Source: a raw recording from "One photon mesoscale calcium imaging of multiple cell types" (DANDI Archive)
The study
One-photon widefield imaging of the dorsal cortex of mice expressing GCaMP6 in one neuron class: excitatory neurons (awake or anaesthetised) or PV, SOM or VIP inhibitory interneurons (awake). The collection was made to compare cortex-wide activity across brain states and cell types.

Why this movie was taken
It is one recording of many, not chosen for its content, and may be uneventful. The mouse is awake, with GCaMP6 in parvalbumin (PV) interneurons; no stimulus or behaviour is recorded. Both hemispheres are seen from above, front at the top. Left: fluorescence at 470 nm excitation, blood vessels dark. Right: 470 nm dF/F minus 395 nm (reference) dF/F, each against the pixel's median in this clip, from -1.1% (black) to +4.9% (white); brighter means more calcium. The signal is pooled; single cells are not resolved. Each wavelength was taken at 10 Hz; three raw frames are averaged per movie frame (0.3 s), 200 frames, 0 to 59.7 s, an excerpt of a longer run. The right panel is smoothed, with dim and saturated pixels damped. Motion and bleaching are not corrected; vessel-shaped changes and flicker outside the brain are residual blood or movement signals. Scale not reliably recorded; the picture may be mirrored.

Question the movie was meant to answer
Does pooled PV-interneuron calcium change across the dorsal cortex of an awake mouse during this minute, and if so where, when and how similarly in the two hemispheres?

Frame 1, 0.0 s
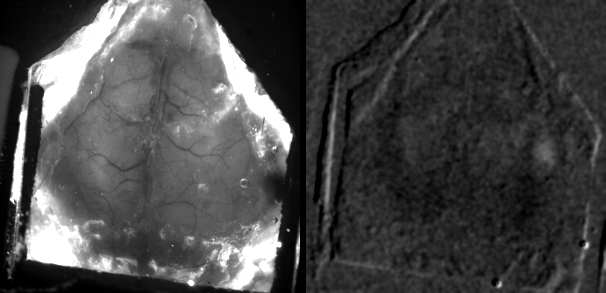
The dorsal cortex of an awake mouse is being filmed through its cranial window, with both hemispheres meeting at the midline vessels. GCaMP6 sits in parvalbumin interneurons, mostly fast-spiking basket cells that inhibit the somata and proximal dendrites of nearby pyramidal cells. Work elsewhere shows that local pyramidal and thalamic axons drive them strongly, so PV activity tends to rise with excitation and restrain it within milliseconds. Spiking admits calcium and brightens GCaMP6, but the sensor's slow decay and the 0.3 s averaging leave only a population envelope, to which neuropil also contributes. The recording asks whether that envelope fluctuates without a delivered stimulus, and whether homotopic areas, linked through the callosum and shared arousal inputs, change together.

At this moment the PV population is mostly near or slightly below its median for the clip, with weak, patchy signal and the posterior cortex a little darker. One lateral area, probably barrel somatosensory cortex, is modestly raised in a compact patch; the opposite hemisphere shows at most a vague, more medial lightening. This could be local PV recruitment or residual blood signal, which one frame cannot separate. The paired bright and dark lines along the window border indicate slight displacement, not neural activity.

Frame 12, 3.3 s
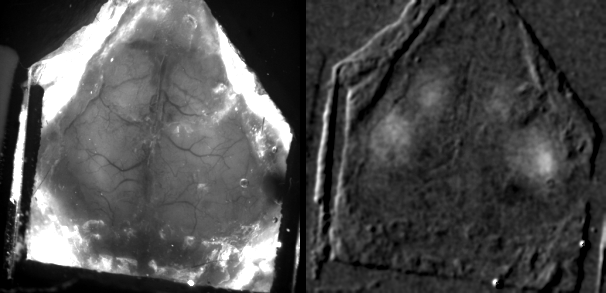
PV interneurons are now active in a paired sensorimotor pattern: a lateral patch in each hemisphere, probably whisker or neighbouring somatosensory cortex, plus a smaller frontal patch nearer the midline on each side, probably motor cortex. Posterolateral cortex is instead 0.5-0.8% below its median on both sides through 0.9 s and dips again at 3.0 s, deeper on the side raised at the start, before partly filling in by 3.3 s. That side's lateral patch peaked at 1.5-1.8 s with only weak signal opposite, weakened by 2.7 s, then rose again. Its partner became a strong compact focus only by 3.3 s, while its frontal patch is the brighter of the two.

These rounded, roughly mirror-placed patches do not follow vessels, and some persisted at 1.2 s when the window-edge displacement lines nearly vanished. That favours local PV recruitment over the residual blood signal considered earlier. Connected sensory and motor areas are known to excite one another and their PV cells; whisking or another movement could drive this, with callosal or shared input linking the sides, but behaviour was not recorded.

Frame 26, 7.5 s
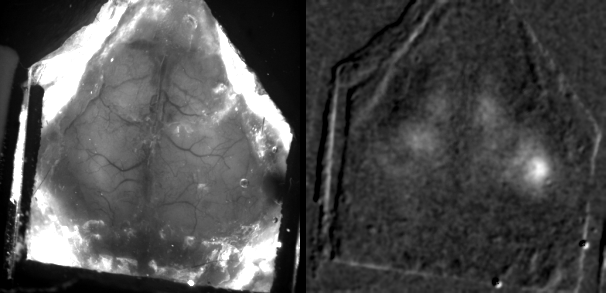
PV interneurons complete one bilateral bout and enter another. Somatosensory recruitment peaks in the sampled frames near 3.9 s, when both lateral patches broaden medially and the already stronger side dominates. It then wanes to near baseline by 6.0 s; sensor decay probably stretches this fall.

At 6.9 s, medial parietal cortex on both sides dips below its median while the stronger side's lateral strip is already rising, so the areas do not simply share one gain. By 7.5 s the dip is gone, a compact lateral focus shines on that side, and its partner responds more weakly and more medially than at 3.3 s. Frontal patches return too, with the brighter one switching hemispheres. The dip's brevity and non-vascular shape suggest transiently reduced PV firing, perhaps from less local excitation, though residual blood signal remains possible. Recurrence supports shared sensorimotor drive, possibly successive movements, with side-specific recruitment.

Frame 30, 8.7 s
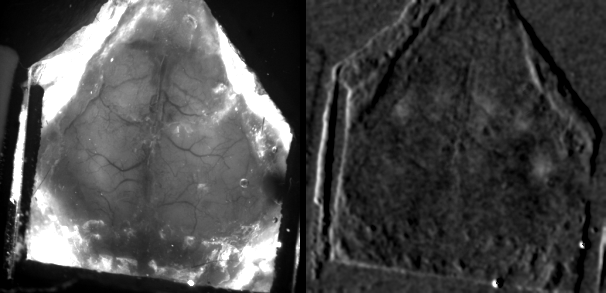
PV interneurons wind down this second bout, but the hemispheres and areas fade at different rates. By 7.8 s the dominant lateral somatosensory focus has already weakened and shrunk to a compact core, whereas its partner keeps a broad patch before fading through 8.1 s. The frontal patches decline with it; the core outlasts them, weak but visible at 8.7 s. Decline within about a second suggests that the excitatory drive ended quickly, with GCaMP6 decay stretching the tail.

Anterolateral to the dominant focus, cortex falls below its median at 7.8 and 8.1 s, when displacement is small. PV firing there may have dropped, although a blood residual is possible. At 8.4 s a small patch brightens within that territory, with a roughly mirror-placed partner; both persist faintly at 8.7 s. These are probably forelimb or face sensorimotor areas, briefly recruited as activity shifts between body representations. Window-edge displacement grows then, which fits a movement but makes these weak patches less certain.

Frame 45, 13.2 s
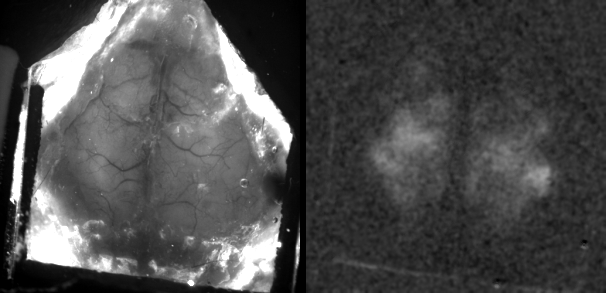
PV interneurons pass from small, shifting foci to the broadest bilateral recruitment described so far. On the dominant side, activity moves to an anterolateral sensorimotor band by 9.6 s, returns to the lateral focus at 10.8 s with a broader, weaker partner, then favours anterior cortex at 11.7 s and lateral lobes at 12.6 s.

Meanwhile medial parietal cortex falls below its median on both sides at 10.2 s, recovers near 11.1 s, and is low again from 11.7 to 12.9 s, with a deeper pocket beside or behind the dominant foci. At 10.2 s the uncorrected 470 nm fluorescence drops while the reference (the difference between the panels) does not, so withdrawn excitation and lower PV firing are likelier than blood. By 12.0 s both drop on the dominant side, so blood absorption probably adds to that dip.

Between 12.9 and 13.2 s, a single frame interval, central somatosensory and medial parietal territory reverses to above median in both hemispheres, and the previously weaker side is now as extensive. Displacement stays very small, so motion explains this poorly, and blood volume changes too slowly. A shared thalamocortical or callosal volley probably recruited both sides; far posterior cortex remains near baseline.

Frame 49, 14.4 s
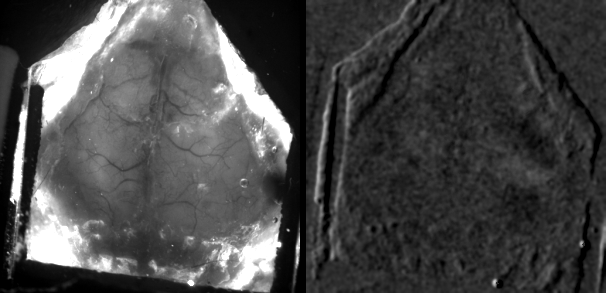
PV interneurons drop out of the broad bilateral state within about a second. Medial parietal signal fades in step on the two sides, still widespread at 13.5 s and weak by 14.1 s. Central somatosensory cortex does not: on the dominant side it has fallen to about 55% of its 13.2 s value by 13.5 s and 10% by 13.8 s, while its partner keeps about 85% and then 40%. GCaMP6 decay should be alike on both sides, so the volley's drive probably lasted about one frame longer in the partner.

The dominant side's lateral focus behaves differently: it weakens with the rest, rebrightens alone at 14.1 s as a compact spot, then shrinks to a faint streak by 14.4 s. That small barrel or neighbouring field probably received separate sensory or local excitatory drive. Weaker anterolateral patches appear on both sides from 13.5 s, separated from the central territory by below-median bands at 13.8 and 14.1 s; reduced PV firing or blood absorption could explain these.

Window-edge displacement reverses direction between 13.8 and 14.4 s but stays small, so it makes the weak patches uncertain without showing whether the mouse moved.

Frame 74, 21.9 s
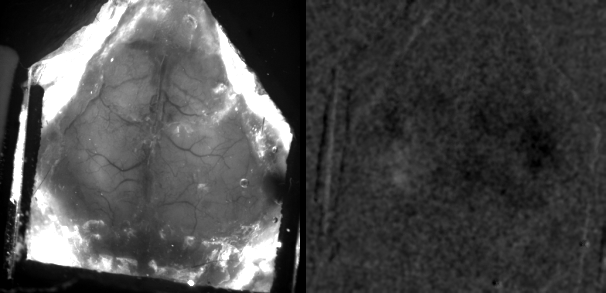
PV interneurons repeat bilateral sensorimotor bouts, with the favoured area and hemisphere changing each time. A weak central patch on the formerly dominant side, with a fainter partner, brightens at 14.7-15.3 s and is nearly gone by 15.6 s. At 15.9-16.2 s central and parietal cortex falls about 0.5% below its median on both sides, just as that side's lateral focus returns. By 16.8 s both lateral fields are active, the formerly dominant side more strongly. By 18.0 s the opposite somatosensory focus leads, with a frontal patch on each side, probably motor cortex. Parietal cortex is low again from 18.9 to 20.1 s; at 20.7 s both hemispheres show broad, nearly equal central patches, probably including limb somatosensory cortex. This fits shared thalamocortical, callosal or arousal drive reaching different body representations.

Window-edge displacement is large at both 16.8 and 19.5 s, yet only the first shows strong patches, and those at 18.0 s appear with little displacement. Misregistration therefore cannot explain them.

The two sides let go unequally: by 21.0 s the formerly dominant side keeps about 60% of its 20.7 s signal, its partner about 90%. By 21.9 s one side keeps a faint lateral focus, while the formerly dominant side dips around the lateral edge of its recent patch. The reference does not darken there, so reduced PV firing is likelier than blood absorption.

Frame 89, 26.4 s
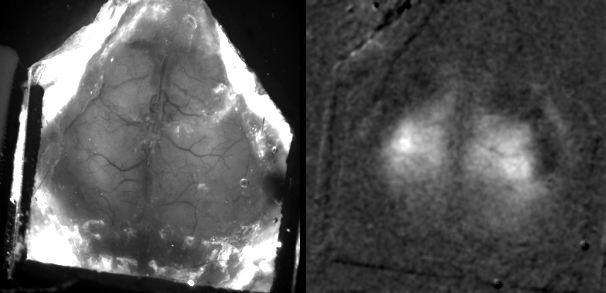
PV interneurons go from reduced activity to two separate bilateral recruitments, first anterolateral, then central. After a brief lateral flicker on both sides at 23.1 s, central-to-frontal cortex sinks below its median in both hemispheres by 23.7 s, deepest and widest on the formerly dominant side. The anterolateral part reverses into paired patches at 24.9 s, probably forelimb or face sensorimotor areas. These are gone by 25.8 s, and within another 0.6 s strong signal fills central somatosensory and neighbouring medial cortex in both hemispheres. The two sides match in extent but not in detail: the formerly dominant side peaks posterolaterally, its partner in a compact, more anterior focus. Far posterior cortex rises only slightly.

The rapid, nearly symmetrical onset fits shared thalamocortical, callosal or arousal drive, with local input setting each focus. The largest window-edge displacement, at 22.8 s, brings no bright patches, so misregistration is an unlikely cause.

In the 23.7-24.0 s dip the uncorrected fluorescence falls while the reference stays level or brightens, which favours reduced PV firing over blood absorption. Much of the territory active at 20.7 s is included, so the dip may be an after-effect of that bout as much as a prelude to the next. The dark rim lateral to the dominant patch was already present at 25.8 s, so this volley did not create it; the reference also darkens there, so blood contributes.

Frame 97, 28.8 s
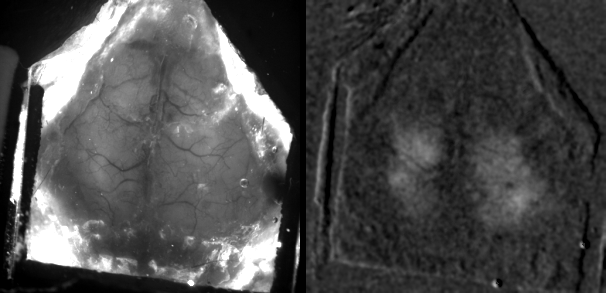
PV interneurons reach their strongest recruitment described so far, and the activity extends backward before ending. From 26.7 s an intense central somatosensory focus in each hemisphere exceeds the range shown. By 27.0 s the formerly dominant side gains a second, posterolateral focus, strongest at 27.6 s, while its partner extends posteriorly more weakly. Through 28.2 s both sides hold broad, nearly mirror-placed territories, including medial strips toward the frontal cortex. This sequence fits shared drive reaching neighbouring body or parietal representations in turn, through local spread or successive inputs.

How long that drive lasted is less certain. Uncorrected central fluorescence peaks at 26.7 s and has lost over a third by 27.6 s, while the reference darkens by about 1.5% over both hemispheres as blood volume rises. In awake mice elsewhere, uncorrected GCaMP likewise falls as the haemodynamic response peaks, and correction restores a sustained response (PMC5003860), so the plateau is probably neural but its length rests on the subtraction. Both sides fade sharply by 28.5 s, leaving roughly a quarter of the peak at 28.8 s, as GCaMP6 decay would.

The foci peak while displacement is slight, so motion cannot explain them. The dark lateral rim vanishes between 26.4 and 26.7 s, too quickly for blood clearance alone; a local PV rise is likelier. Anterolateral cortex dips around 27.6 s, where the reference also darkens, so blood absorption contributes.

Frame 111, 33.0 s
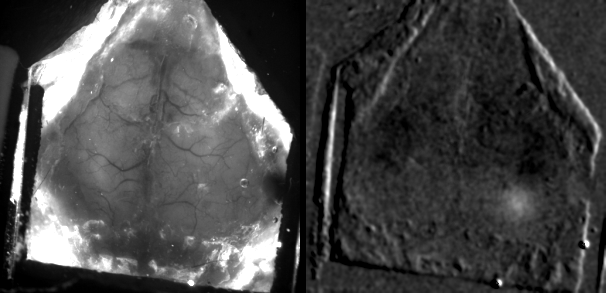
PV interneurons leave the shared bilateral state, and activity persists in only one hemisphere. By 29.4 s the paired central patches have largely faded, but the formerly dominant side keeps its posterolateral focus through 30.3 s. It nearly disappears by 31.2 s, then rebrightens abruptly at 31.8 s, to about 1.7%, and holds as a compact spot through 33.0 s, with no partner opposite. This second rise cannot be lingering GCaMP6 decay; it needs renewed drive. The focus lies behind the lateral patches seen earlier, probably in posterior parietal or rostrolateral visual cortex. Rostrolateral cortex sits between visual and somatosensory cortex and receives input from both (PMC12436497), so a one-sided whisker, visual or local excitatory input could act there.

Meanwhile medial frontal and central cortex falls below its median on both sides at 31.2-31.5 s, when displacement is slight, eases as the focus returns at 31.8 s, and dips again by 32.4 s, deepest anterolaterally in both hemispheres. In the first dip the uncorrected fluorescence falls while the reference is level, so shared withdrawal of excitation probably lowers PV firing. Displacement is moderate at 33.0 s, so movement may accompany the focus, but it does not explain its rounded, one-sided shape.

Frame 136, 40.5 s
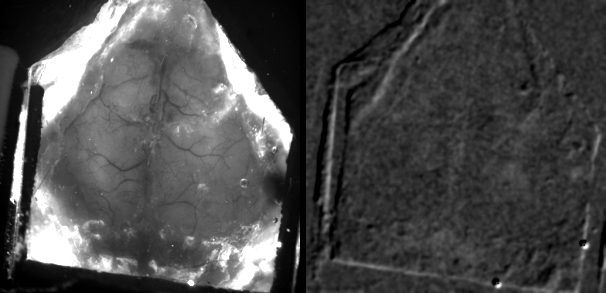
PV interneurons settle into a low-amplitude state in which central sensorimotor cortex dips in both hemispheres while one posterolateral focus returns in weakening pulses. That focus has fallen to about a third by 33.9 s, flickers at 34.8 s, is broader and stronger at 35.4-36.0 s, has nearly gone by 37.5 s, and reappears more weakly at 38.1-38.7 s. Its opposite side shows only a vague lightening. Such returns suggest repeated one-sided input and not one long GCaMP6 decay.

Central dips are paired and deepest from 33.3 to 34.5 s, near 0.8% below median. The uncorrected fluorescence falls with them and the reference changes little, so shared loss of excitation and lower PV firing are the likelier cause. The weak dips at 36.6 s differ: fluorescence is then raised at both wavelengths across the cortex and midline vessels, as when blood absorbs less, and the dips appear only after subtraction, so they are not secure. Frontal cortex, probably motor, stays modestly raised on both sides from 35.4 s and peaks at 37.8 s, when anterolateral patches join it; displacement is larger then, but the frontal signal persists at 38.1 s with less.

A small anterolateral spot on the focus side persists at 39.3 s; by 40.5 s both hemispheres are near baseline, with only faint traces left.

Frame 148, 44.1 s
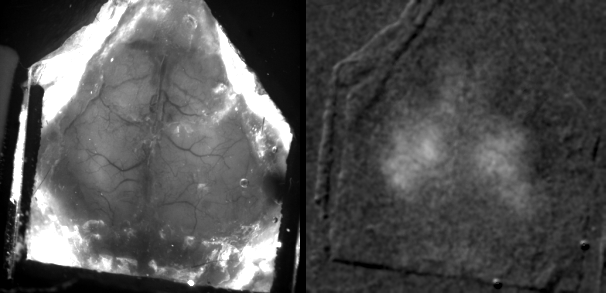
PV interneurons pass from a quiet state into a new bilateral volley. Central and medial parietal cortex sits slightly below its median on both sides at 41.1 s. By 42.3 s the dips are a compact pair in lateral sensorimotor cortex, and they persist more weakly through 43.5 s. In these compact dips the uncorrected fluorescence barely falls while the reference brightens by 0.3-0.4%, so they owe more to falling blood absorption and its subtraction than to a clear drop in PV firing.

Central somatosensory and adjoining medial cortex brightens in both hemispheres at 43.8 s and peaks at 44.1 s, with a weaker medial frontal extension. The volley covers most of the shallow 41.1 s dips; of the compact pair it covers the one opposite the recurring posterolateral focus, while the other stays mostly outside it, lateral to the active territory. The side opposite the focus is now stronger, while the focus side tapers posterolaterally, where it was already faintly raised at 43.5 s. Far posterior cortex rises only slightly. Similar window-edge displacement at 41.1 s produced no such patches, so motion does not explain them. The near-simultaneous onset again fits shared thalamocortical, callosal or arousal drive, with local inputs probably setting each side's shape.

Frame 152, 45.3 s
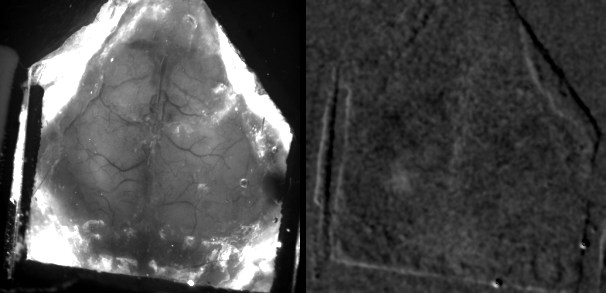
PV interneurons lose the shared bilateral drive within about a second, and the hemispheres let go at slightly different rates. On the side with the recurring posterolateral focus, central somatosensory signal has dropped by about a third by 44.4 s and is a quarter of its peak by 44.7 s. Its partner, with a medial frontal extension, has lost only about a tenth and then a half. The same sensor decay should operate on both sides, so excitation probably lasted a few tenths of a second longer in the partner.

Both territories then contract posterolaterally. At 44.7 and 45.0 s each side keeps a compact remnant, stronger in the partner, where only a faint spot survives at 45.3 s. There the central part was at least as bright at 44.1 s, so its earlier loss suggests more sustained input to the posterolateral field, probably posterior somatosensory or neighbouring parietal cortex. The remnants persist when displacement is small at 45.0 s, so motion does not explain them. Displacement is somewhat larger at 44.4 and 44.7 s, but too slight to show whether the mouse moved. Shallow lateral and anterolateral dips appear on the focus side by 44.7-45.0 s and on the partner side at 45.3 s, where the reference also darkens; reduced PV firing and blood absorption may both contribute.

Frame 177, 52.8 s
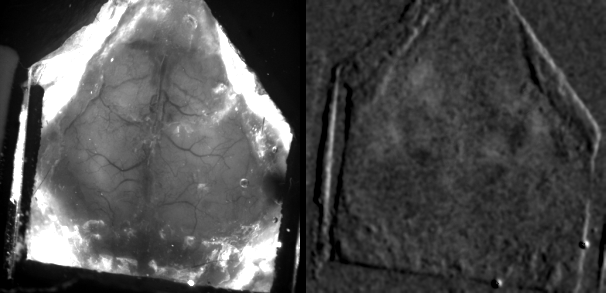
PV interneurons go from a brief one-sided recruitment into repeated paired suppression, then partly recover. At 46.5 s a compact lateral focus brightens on the formerly dominant side, where the last volley had already faded, so it needs fresh local or sensory drive; around it central cortex dips on both sides at 46.8 s. The focus is gone by 47.7 s, with a small lateral return at 48.9-49.2 s.

Central sensorimotor cortex then falls by about 0.9% in both hemispheres at 48.6-48.9 s and rebounds by 49.5 s. The uncorrected fluorescence falls too while the reference does not darken, so shared withdrawal of excitation probably lowers PV firing. The next paired dip, at 50.1-50.7 s, looks as deep, and at 51.6 s it extends laterally on the formerly dominant side while its partner's shallows. Here the uncorrected fluorescence lies close to its median and the reference is raised by up to 0.8%, so this dip largely comes from subtraction as blood absorption falls; any loss of PV firing is less certain. The raised midline strip, bright at both wavelengths, also fits reduced absorption.

By 52.8 s the dips have largely filled in, and weak lateral patches flank them on both sides, with a frontal patch on the partner side. This suggests returning sensorimotor drive, though moderate displacement makes these patches less certain.

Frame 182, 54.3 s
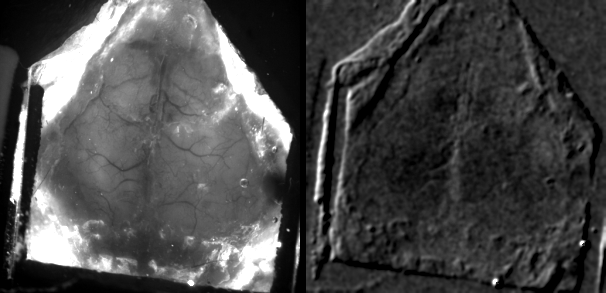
PV interneurons do not build the recovery at 52.8 s into a bout; within about a second, central sensorimotor cortex returns to paired suppression. The weak lateral patches linger at 53.1 s and are largely lost by 53.4 s. By 53.7 s rounded dips occupy central cortex in both hemispheres, and they broaden by 54.0 s, with the partner side now at least as affected as the formerly dominant side. That side's frontal patch, probably motor cortex, outlasts the lateral ones: it is still compact at 53.7 s, with a weaker counterpart opposite, faint at 54.0 s and gone by 54.3 s, when below-median signal reaches medial frontal and parietal cortex.

Both dips and frontal patch are clear at 53.7 s, when displacement nearly vanishes, so neither is a motion effect. Uncorrected fluorescence falls by about 1% in the partner's dip at 53.7-54.3 s, and the reference also falls there by about 0.4%. Shared loss of excitatory drive could therefore lower PV firing, with blood absorption a likely contributor, mostly on the partner side. The midline strip stays raised at both wavelengths, the opposite change, so it is not evidence for blood darkening in the dips.

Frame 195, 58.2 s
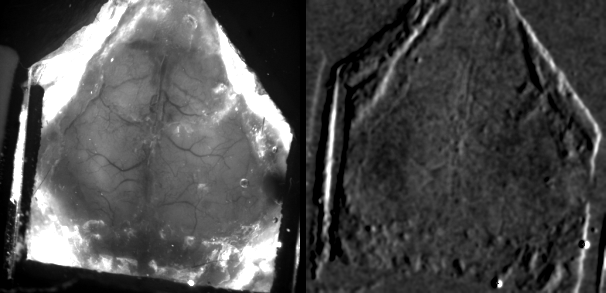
PV interneurons swing rapidly between paired suppression and weak recruitment, without building a strong shared bout. By 54.9 s the suppression deepens from central into medial frontal cortex in both hemispheres, while a lateral streak stays active on one side. One frame later, at 55.2 s, the central territories have reversed to above median, and that same side gains a lateral focus. The dips return just as abruptly at 55.8 s, deepen through 56.7 s, then tighten at 57.0 s beside small, roughly mirror-placed lateral patches, probably whisker or neighbouring somatosensory cortex.

Dips and patches coexist at 54.9 and 57.0 s, when displacement nearly vanishes, so PV drive is probably redistributed between body representations and not changed uniformly. The 54.9 s dip is present in the uncorrected fluorescence with the reference nearly level, and it reverses within 0.3 s, so blood is a poor explanation and a change in PV firing a good one. The 56.7-57.0 s dips are less secure on the side with the streak, because much of their depth comes from a brightening reference.

By 57.6 s one lateral patch broadens and weak frontal patches, probably motor cortex, appear on both sides. All have largely faded by 58.2 s, leaving shallow dips; large, reversed displacement makes these dips uncertain.

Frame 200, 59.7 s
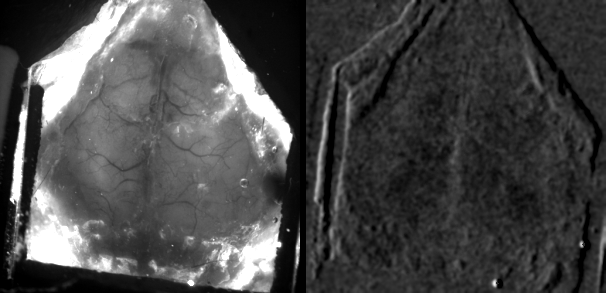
PV interneurons end the minute in a quiet, mildly suppressed state, without starting another bout. Shallow below-median territories persist in central-to-lateral sensorimotor cortex of both hemispheres. They are still paired at 58.8 s, when displacement is small, so the dips I called uncertain at 58.2 s are credible. They ease at 59.4 s, with at most a vague lightening, and return by 59.7 s, reaching farther back. Uncorrected fluorescence falls with them at both times while the reference is nearly level, so these are probably weak changes in shared excitatory drive to PV cells and do not amount to distinct recruitments.

"Suppressed" here means below each pixel's median for the clip, so loss of ordinary background drive is enough to explain it, without active silencing. The raised midline strip again follows vessels and is bright at both wavelengths, as when blood absorbs less. Cortical fluorescence shows no steady decline over the minute, so bleaching does not explain the low late values.

Over the minute, PV activity changed mostly in sensorimotor and parietal cortex, in bouts of a second or two, often bilateral but unequal in strength and timing; far posterior cortex took little part.

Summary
Parvalbumin interneurons receive strong local and thalamocortical excitation and restrain nearby pyramidal cells, so their pooled calcium probably follows excitatory drive, smoothed by GCaMP6 decay. From a near-baseline start with one lateral patch, sensorimotor cortex produced paired bouts around 3.3-3.9 and 7.5 s, then broad bilateral recruitment that appeared within one frame at 13.2 s and was mostly gone by 14.1 s. Further bouts at 16.8-20.7 s changed favoured area and hemisphere. The strongest, at 26.4-28.2 s, spread posteriorly in both hemispheres and had fallen to about a quarter at 28.8 s. One hemisphere then kept a recurring posterolateral focus, seen at intervals until 38.7 s. A last broad volley peaking at 44.1 s ended by 45.3 s, except for a faint one-sided remnant. Paired central dips came between bouts throughout, deep at 23.7, 33.3-34.5, 48.6-48.9 and 54.9 s, and the minute ended slightly below median. Shared thalamocortical, callosal or arousal input probably times the bouts, while local input shapes each side.

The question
Yes: pooled PV-interneuron calcium changed, mainly in somatosensory, medial parietal and frontal motor territories, while far posterior cortex took little part. Area names are inferred from position. The hemispheres often rose and fell together (their mean signals correlate at about 0.95), clearest at 13.2 and 26.4-28.2 s, with 28.8 s showing the paired fade. They were not copies: peaks differed in place and strength, and 0.0, 32.4 and 45.3 s show one-sided foci. The movie answers where and when clearly at areal scale. The below-median periods are answered partly. Many, including 10.2, 23.7, 33.9, 48.9 and 54.9 s, are present in the uncorrected fluorescence with the reference nearly level in most of the dip, as lower calcium would give. Those at 36.6, 42.3-43.5 and 50.1-51.6 s come largely from a brightening reference, and the length of the plateau after 27 s rests on subtracting a large blood response. It does not identify the drive.

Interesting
1. One posterolateral focus, probably in posterior parietal or rostrolateral visual cortex, returned without a clear partner between 29.4 and 38.7 s, after a shared bout. It could reflect one-sided whisker or visual input, or lasting local excitability. I am confident of the recurrence, unsure of the cause. Whisker and eye video with sensory mapping would test it.

2. Some recruitments reversed a dip in overlapping territory within one frame (12.9 to 13.2 s, 54.9 to 55.2 s). Withdrawn excitation might prepare a synchronous volley, but the volley at 26.4 s followed no central dip and several deep dips (33.9, 48.9 s) led to no strong bout, so the order may be chance or an after-effect of earlier bouts. Confidence is low. Event-aligned averages over many runs, with full haemodynamic correction and PV-unit recordings, could decide.

3. After the shared volleys at 13.2, 20.7 and 44.1 s, the same hemisphere's central territory fell faster: one frame after the peak it kept about 55-70%, its partner 85-90%. The strongest volley showed no clear difference. Excitation may be ended separately in each hemisphere. Confidence is moderate for the lag, which is about one movie frame, and low for the mechanism. Unaveraged 10 Hz frames, bilateral electrophysiology and callosal silencing could test it.

